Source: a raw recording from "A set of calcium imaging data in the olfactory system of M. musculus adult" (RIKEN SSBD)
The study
In vivo two-photon GCaMP imaging (Olympus FV1000) of the adult mouse olfactory system, from sensory neurons to mitral/tufted cells. The collection was made to compare activity during nasal airflow (natural breathing, artificial sniffing or continuous flow) and during odors at several dilutions.

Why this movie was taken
It is one odor trial of many; the label 'bz2000' is read as benzaldehyde 1:2000. The target is olfactory bulb glomeruli, with signal probably from mitral/tufted cell dendrites (inferred); the GCaMP variant is not recorded. Artificial sniffing is inferred, one cycle per 0.6 s. Both panels show the same 441 x 24 µm strip, 0.66 µm per pixel. Top: gray fluorescence, fixed contrast, lightly smoothed. Bottom: dF/F against the mean of 36-41 s (4 µm blur): black no change, red +30%, yellow +80%, white +150% or more, blue -25%, cyan -50%. There are 275 frames, 0.102 s apart, each the mean of 3 scans, from 36.0 to 63.9 s of a 70 s recording. Stimulus times are not recorded; onset near 43 s is only inferred from sampled trials of the series, and offset is unknown. There is no motion or bleaching correction, and detector offset is not subtracted.

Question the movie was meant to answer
Does fluorescence along the strip change during the odor trial, and if so where, when, in which direction and with what relation to the sniff cycle?

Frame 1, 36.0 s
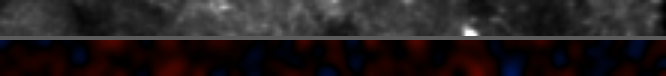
The strip crosses the glomerular layer of the olfactory bulb, where axons of sensory neurons that share one odorant receptor converge on the apical dendrite tufts of mitral and tufted cells. In this circuit, each inhalation carries odorant to the nose, the axons release glutamate and the tufts depolarise, while periglomerular and short-axon cells inhibit within and between glomeruli. GCaMP, probably in mitral/tufted dendrites here, reports the resulting calcium entry. Airflow alone can also drive the sensory neurons, many of which are mechanosensitive, so tufts may already follow the artificial sniff before odor. The trial asks which glomeruli benzaldehyde excites or suppresses, and whether that response keeps the 0.6 s rhythm.

For now the tufts appear to be at rest. Broad patches of mottled neuropil, probably glomeruli, are separated by dimmer gaps that may be periglomerular borders or vessels. One compact, very bright spot could be a cell body or strongly labelled process, and its steady brightness need not mean activity. Fluorescence deviates only weakly, up and down, in small patches that do not follow these territories, which fits noise or slight movement better than a glomerular response. A single frame cannot reveal sniff coupling, and calm is partly built in because this period defines the baseline.

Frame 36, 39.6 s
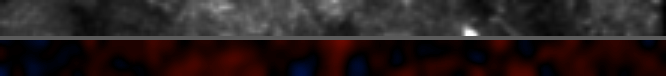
The tufts show no odor-like response, but their resting calcium already follows the artificial sniff. Beyond the bright spot the signal rises and falls every 0.6 s, with peaks at 36.5, 37.0, 37.7, 38.3, 38.9 and 39.5 s, swinging between about -8 and +10%. Repeating with the cycle before any odor response, this fits airflow-driven glutamate release from mechanosensitive sensory axons. In other work airflow alone drives about half of all glomeruli, to differing degrees (PMC13116878).

Other territories pulse more weakly, by about 2-3% around their mean. Those between the dim gap and the bright spot peak about 0.2 s later than the rest, so neighbouring glomeruli probably have their own phase in the sniff.

A slower change is added in the central neuropil, which sags by 5-8% around 38.3 s and is back slightly above baseline by 39.6 s. Weak ongoing input or local inhibition shared by neighbouring tufts could cause this, as could a slight focus change. The fine processes and the bright spot hold their places.

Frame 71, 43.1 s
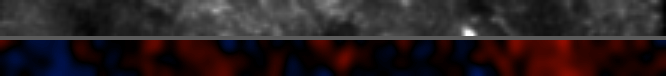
The tufts still show no benzaldehyde response, and beyond the bright spot they keep pulsing with each sniff. Their calcium peaks at 40.1, 40.7, 41.3, 41.9, 42.5 and 43.1 s and falls below baseline between, a swing of roughly -8 to +8% with no sustained rise. The higher level at 43.1 s is therefore another sniff peak. The dimmer zone there pulses in step with the mottled neuropil, perhaps through sparse or out-of-focus dendrites.

The central neuropil adds something less regular: two enlarged pulses at 40.1 and 40.7 s, reaching about +9 and +12%, after which it returns to baseline by 41.0 s. Spontaneous input shared between glomeruli, or a sniff that happened to drive these tufts harder, could do this, and a slight focus shift cannot be excluded. Because this rise lies within the baseline period, it makes the earlier sag look deeper. Tufts between the dim gap and bright spot continue to peak about 0.2 s after the others.

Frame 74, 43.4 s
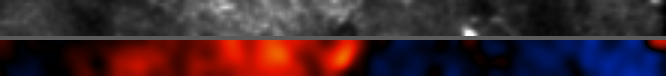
The tufts now begin what is probably their benzaldehyde response, with calcium rising in one group of glomeruli. The strip is near baseline at 43.2 s. Within two frames, about 170-200 µm of central neuropil climbs, reaching roughly +50% at its strongest points, with the steepest rise in the last step. The rise ends sharply at the dim gap and has several peaks, including one at a small tuft in the gap itself, so more than one glomerulus may be involved. Such speed fits synchronous glutamate release from sensory axons after an inhalation, followed by dendritic calcium entry.

Beyond the bright spot, calcium falls from its sniff peak at 43.1 s to about -8%, deepest at -10 to -15% toward the far end. This is the size and timing of the ordinary low point between sniffs there, so inhibition cannot be claimed yet; the next pulse, due near 43.7 s, will test it. The landmarks stay put, so movement poorly explains the central rise.

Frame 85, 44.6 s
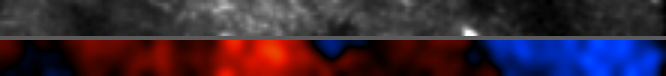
The tufts' probable benzaldehyde response splits into opposing courses. Central tufts reach about +70% at their strongest points at 43.6-43.7 s, ease slightly, rise again at 44.1 s and fall to about +40% at most by 44.6 s. The second rise, about 0.5 s after the first, probably reflects a second inhalation's glutamate release adding to calcium not yet cleared.

The small tuft at the dim gap responds only once: it peaks at 43.6-43.7 s and is near rest by 44.6 s, with part below baseline. It may belong to another glomerulus that adapts or is inhibited sooner.

Beyond the bright spot, the sniff pulses due near 43.7 and 44.3 s do not appear, and calcium sinks to about -18% on average and -25% at its lowest. Losing the airflow rhythm together with the resting level points to lost sensory drive, more than to a focus shift. Inhibition of sensory terminals, or benzaldehyde acting directly on those sensory neurons, could do this.

Tufts between gap and bright spot dip slightly, then give a first small pulse at about 44.5 s, roughly a second after the central onset.

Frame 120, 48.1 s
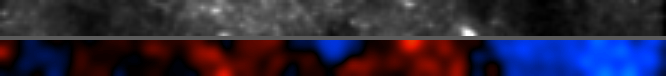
The central tufts answer sniff after sniff while their benzaldehyde response declines. Calcium peaks at 44.9, 45.5, 46.0, 46.7, 47.2 and 47.8 s, falling from about +35% to +18%, with low points of roughly +17% at 45.2 s and +6% at 48.1 s. In other work, habituation of such responses over tens of seconds came mostly from adapting sensory neurons (PMC4585128); feedback inhibition could also contribute here.

Tufts between the dim gap and bright spot join late: their pulses grow from 44.5 s to about +18% at 46.3 s, each peaking some 0.2 s after the central ones. A later, slower-building odor drive with its own sniff phase is likely.

Beyond the bright spot, calcium stays near -20%, deepest about -30%, and the sniff rhythm shrinks from about 7% to 1%. The small tuft at the dim gap also sits below rest and stops pulsing. Reduced sensory release explains both losses better than focus alone. The tissue does shift sideways by roughly half a micrometre, however, which accounts for the paired gain and loss at the bright spot.

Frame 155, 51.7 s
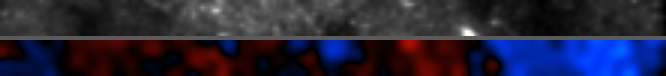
The central tufts remain coupled to the sniff, but each benzaldehyde-period pulse starts from a lower level. Near the centre, calcium peaks fall from about +16% at 48.4 s to +6% at 51.6 s and low points drop from about +3% to slightly below baseline, while the more distant central tufts still swing between about +1 and +9%. The flicker around rest is therefore a regular 0.6 s rhythm on a declining level, as expected if sensory neurons adapt while each inhalation still releases some glutamate.

Tufts between the dim gap and bright spot also keep pulsing about 0.2 s later, their peaks shrinking from about +15 to +8%. One small bright process there stays raised, and slow sideways drift may add to that steady part.

The stretch beyond the bright spot holds near -20%, with pulses of only 1-2%, and the small tuft at the dim gap stays low with almost none. A lasting focus change could lower the level, but these tufts lose their rhythm while others in the same strip keep theirs, so prolonged loss of airflow-driven input is more likely.

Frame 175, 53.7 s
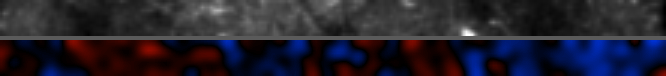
The tufts beyond the bright spot begin to regain their sniff pulses while central tufts continue theirs around rest. The suppressed stretch stays near -20% at 52.3-52.4 s, eases to -15% at 52.7 s, sinks to -18% at 53.0 s, then jumps to about -8% at 53.2 s, falls back to -14% at 53.5 s and returns to -8% by 53.7 s. These upswings come at the sniff interval, so individual inhalations are starting to release glutamate there again, from a level still below rest. Waning inhibition or a weaker odor action on those sensory neurons could allow it.

Central calcium peaks at 52.0, 52.7 and 53.2 s, with low points at 52.3-52.4, 53.0 and 53.6 s, swinging between about +6 and -7%. It rises nearly in step with the recovering stretch, while tufts between the dim gap and bright spot peak later in the cycle, at 52.3, 52.9 and 53.5 s. Different phases within one strip make a single movement of the tissue a poor explanation.

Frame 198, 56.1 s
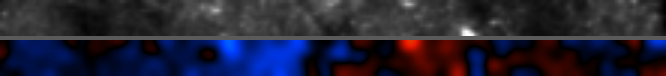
The tufts beyond the bright spot escape their long suppression as central tufts lose both calcium and clear sniff pulses. Until 55.2 s the suppressed stretch stays at about -11 to -17%, with small pulses at 54.4 and 55.0 s. It then jumps from -14% at 55.4 s to +10% at 55.7 s and falls back to around -3 to 0% by 56.0-56.1 s, probably a first full sniff burst.

Central tufts give their last clear pulse at 55.0-55.1 s, miss the one due near 55.7 s and sink, with the part nearest the gap reaching about -17 to -20% and locally -23%. Between the dim gap and bright spot, calcium jumps to about +11% at 55.2 s and its pulses merge into a plateau until 56.0 s.

Three territories changing course within half a second fits odor ending at about 55.3 s, some 12 s after onset, though no valve time confirms it. In the companion airflow trial, the raised pulsing also lasts about 12 s. Inhibition left by the earlier activity, or adapted sensory neurons firing below their resting rate, could depress the central tufts.

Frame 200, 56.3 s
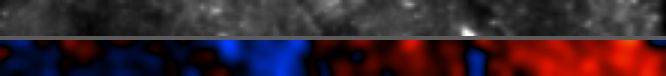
The tufts beyond the bright spot fire again with the next sniff, now well above rest. From near baseline at 56.1 s, their calcium signal climbs to about +13% on average at 56.2 s and +21% at 56.3 s, reaching +25 to +30% in the far mottled neuropil and +43% at its strongest point. Such speed suggests a synchronous burst of glutamate from sensory axons, reaching tufts no longer suppressed.

This rise comes 0.6 s after the one at 55.7 s and is larger. The same tufts pulsed at this interval and sniff phase before benzaldehyde, so returning airflow drive is the likeliest cause, with rebound or an odor-off response possibly enlarging it.

The bright spot's paired gain and loss barely changes during the jump, so sideways movement explains it poorly. Central tufts do not share the rise: those nearest the dim gap stay at about -15 to -20%, so the drive is regional, and perhaps they are still inhibited or adapted.

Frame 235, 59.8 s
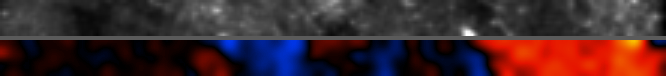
The tufts beyond the bright spot pulse with every sniff, and both their calcium peaks and low points climb. Peaks at 56.3, 56.9, 57.5, 58.1, 58.7, 59.3 and 59.8 s grow from about +21 to +33%, reaching almost +70% at one small site in the far neuropil. Signal drops between them, for example to about +4% at 56.6 s, +9% at 58.4 s and +14% at 59.5-59.6 s. Each inhalation probably releases a burst of sensory glutamate, and calcium sums because it is not fully cleared before the next.

The peaks exceed the +4 to +12% seen before odor, so airflow drive alone at its old strength does not suffice. Rebound after suppression, or sensory neurons made more excitable by it, could raise the response.

The small tuft at the dim gap also regains pulses, reaching about +11% at 59.3 s. Central tufts nearest it stay at about -10 to -16%. Between the gap and bright spot, the late-phase pulses sink from about +10% to rest by 58.5-59 s, as expected if their odor drive has ended.

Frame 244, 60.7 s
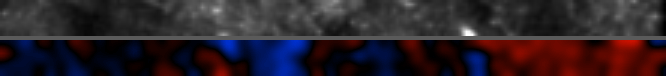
The tufts beyond the bright spot continue to pulse with the sniff. Their calcium signal falls from about +33% at 59.8 s to +15% by 60.1-60.2 s, returns to about +32% at 60.4 s, and falls again to around +11% by 60.7 s; the far neuropil swings further, to nearly +40%. Sensory axons probably release glutamate in a burst with each inhalation, and calcium is partly cleared between bursts. Troughs above rest still allow some summation.

Central tufts nearest the dim gap stay around -10% with little pulsing, perhaps inhibited or still deprived of input. The small tuft at the gap rises to about +9% at 60.4 s, and more distant central tufts to about +6%, so they share the drive weakly.

The bright spot's edge changes little, which argues against lateral movement, but a sniff-linked focus change could add to the swing. The shared phase with the pulses seen before odor favours returning airflow drive, while the raised level leaves room for rebound or an odor-off response.

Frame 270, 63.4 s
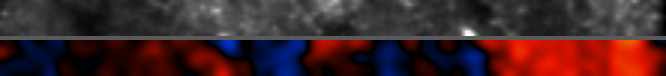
The tufts beyond the bright spot keep pulsing once per sniff, but the response has stopped growing and eases slightly. Calcium peaks at 61.0, 61.7, 62.3, 62.9 and 63.4-63.5 s reach about +25 to +29%, compared with +32 to +34% near 60 s, and low points at 61.4, 62.0, 62.6 and 63.2 s fall to about +6 to +13%. Sensory adaptation, or a fading rebound, could slowly weaken the drive, while each burst of release still exceeds the swings seen before odor.

Central tufts farther from the dim gap rise to about +6% at 63.4 s and the small tuft at the gap to about +8%, so they share the drive weakly. Those nearest the gap creep up toward -5% at peaks, though locally still about -13%, whether from inhibition, lost input or lasting focus drift. Between the gap and bright spot, tufts pulse faintly around rest and again peak late in the cycle.

The rhythm and its unchanged phase favour airflow-driven input, but residual odor cannot be excluded.

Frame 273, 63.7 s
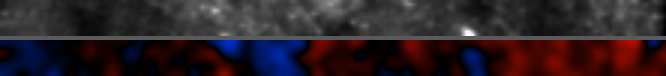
The tufts beyond the bright spot finish a calcium pulse, and this fall happens within a fraction of a sniff. Their signal holds near +27% at 63.4-63.5 s, drops to about +19% by 63.6 s and reaches roughly +10% by 63.7 s, with the far mottled neuropil falling from about +32 to +11%. The release burst has probably ended, leaving pumps and buffers to clear dendritic calcium before the next inhalation.

Losing more than half of the signal in about 0.2 s would need a fast GCaMP, and dim zones fall together with neuropil, so a sniff-linked focus change may add to the swing. Focus alone is unlikely, because the same stretch nearly stopped pulsing during odor while other tufts continued.

Central tufts farther from the gap lose part of their weak rise too, hinting at shared drive, while those nearest it move only from about -4 to -8%. Between the gap and bright spot, calcium rises as the far stretch falls, in keeping with its later sniff phase.

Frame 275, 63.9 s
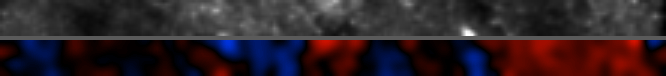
The tufts beyond the bright spot probably begin another sniff-linked burst as the movie ends. Their calcium signal bottoms out at about +7% at 63.8 s, then climbs to about +12% at 63.9 s across most of the stretch. A new peak would be due near 64.0 s, so fresh glutamate release at inhalation is likely, though one small step is weak evidence by itself.

The small tuft at the dim gap also rises, while tufts between it and the bright spot dip, as their later sniff phase predicts. Central tufts nearest the gap stay around -7%, locally about -12%.

Over the trial, central tufts showed strong, probably odor-driven excitation that declined over about 12 s with sniff-coupled pulses. Tufts between the gap and bright spot gave later, weaker pulses, while those beyond the bright spot, which followed airflow at rest, lost their rhythm and then regained it more strongly. Stimulus offset is unrecorded, so airflow return, rebound and odor removal cannot be fully separated for that late activity.

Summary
In the olfactory bulb, sensory axons release glutamate onto mitral/tufted dendrites in glomeruli, while local interneurons inhibit within and between them. GCaMP, probably in those dendrites, reported calcium. Before odor the tufts already followed the 0.6 s sniff, most strongly beyond the bright spot (about -8 to +10%), which fits airflow-driven input. At 43.3-43.4 s central tufts gained calcium abruptly, reaching about +70% locally at 43.6 s. Their signal then declined toward rest over about 12 s, pulsing at each sniff, probably through sensory adaptation or inhibition. Tufts between the dim gap and bright spot joined from 44.5 s, peaking at about +18%.

Tufts beyond the bright spot instead sank to about -20% and nearly lost their pulses. Weak pulses returned from about 53 s. Around 55.3 s the territories changed course within half a second: central tufts fell below rest (about -10 to -18% nearest the gap), and those beyond the bright spot jumped above it, then pulsed between roughly +5-15% and +20-34% to the end. Slow sideways drift of about half a micrometre may contribute to lasting changes, and unsubtracted detector offset makes all percentages conservative.

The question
The movie answers most of it. Fluorescence changes clearly, by region and in both directions. Central tufts rise from 43.3-43.4 s, tufts between gap and bright spot from 44.5 s, and those beyond the bright spot fall after 43.7 s, then rise from 55.7 s. The sniff relation is strong: swings near 1.67 Hz are present before, during and after the probable odor period, and the tufts between gap and bright spot peak about 0.2 s later than the others. What changes with the trial is the strength of the rhythm, from about 7% to 1% and then 10% around the mean beyond the bright spot. Without a sniff trace, absolute phase is unknown. The common turn at 55.3 s suggests odor offset, but no valve time confirms it, and this is one trial without motion correction.

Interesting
1. Tufts beyond the bright spot lose airflow-coupled pulsing during odor and regain it more strongly afterwards. In the companion airflow trial, the same stretch and the tuft at the gap rise sharply with more airflow, so the two places suppressed here after onset are airflow-sensitive. Reduced sensory release is my preferred explanation: elsewhere, suppression of mitral/tufted calcium nearly always came with reduced glutamate (PMC8059884). I am confident of the switch, less of its cause. Recorded valve times, glutamate imaging and varied odor durations would test this.

2. Neighbouring glomeruli hold different sniff phases, about 0.2 s apart, both at rest and during odor. I am confident of the difference; whether it reflects sensory delay or local inhibition is open. Simultaneous sniff recording and imaging of sensory axon terminals would help.

3. Central tufts nearest the gap, among the most excited early, fall below rest at about 55.3 s, just when their clear pulses end. Adapted sensory neurons or lasting inhibition are possible; confidence is moderate because of drift. Repeats with a calcium-independent reference and GABA receptor block could separate them.

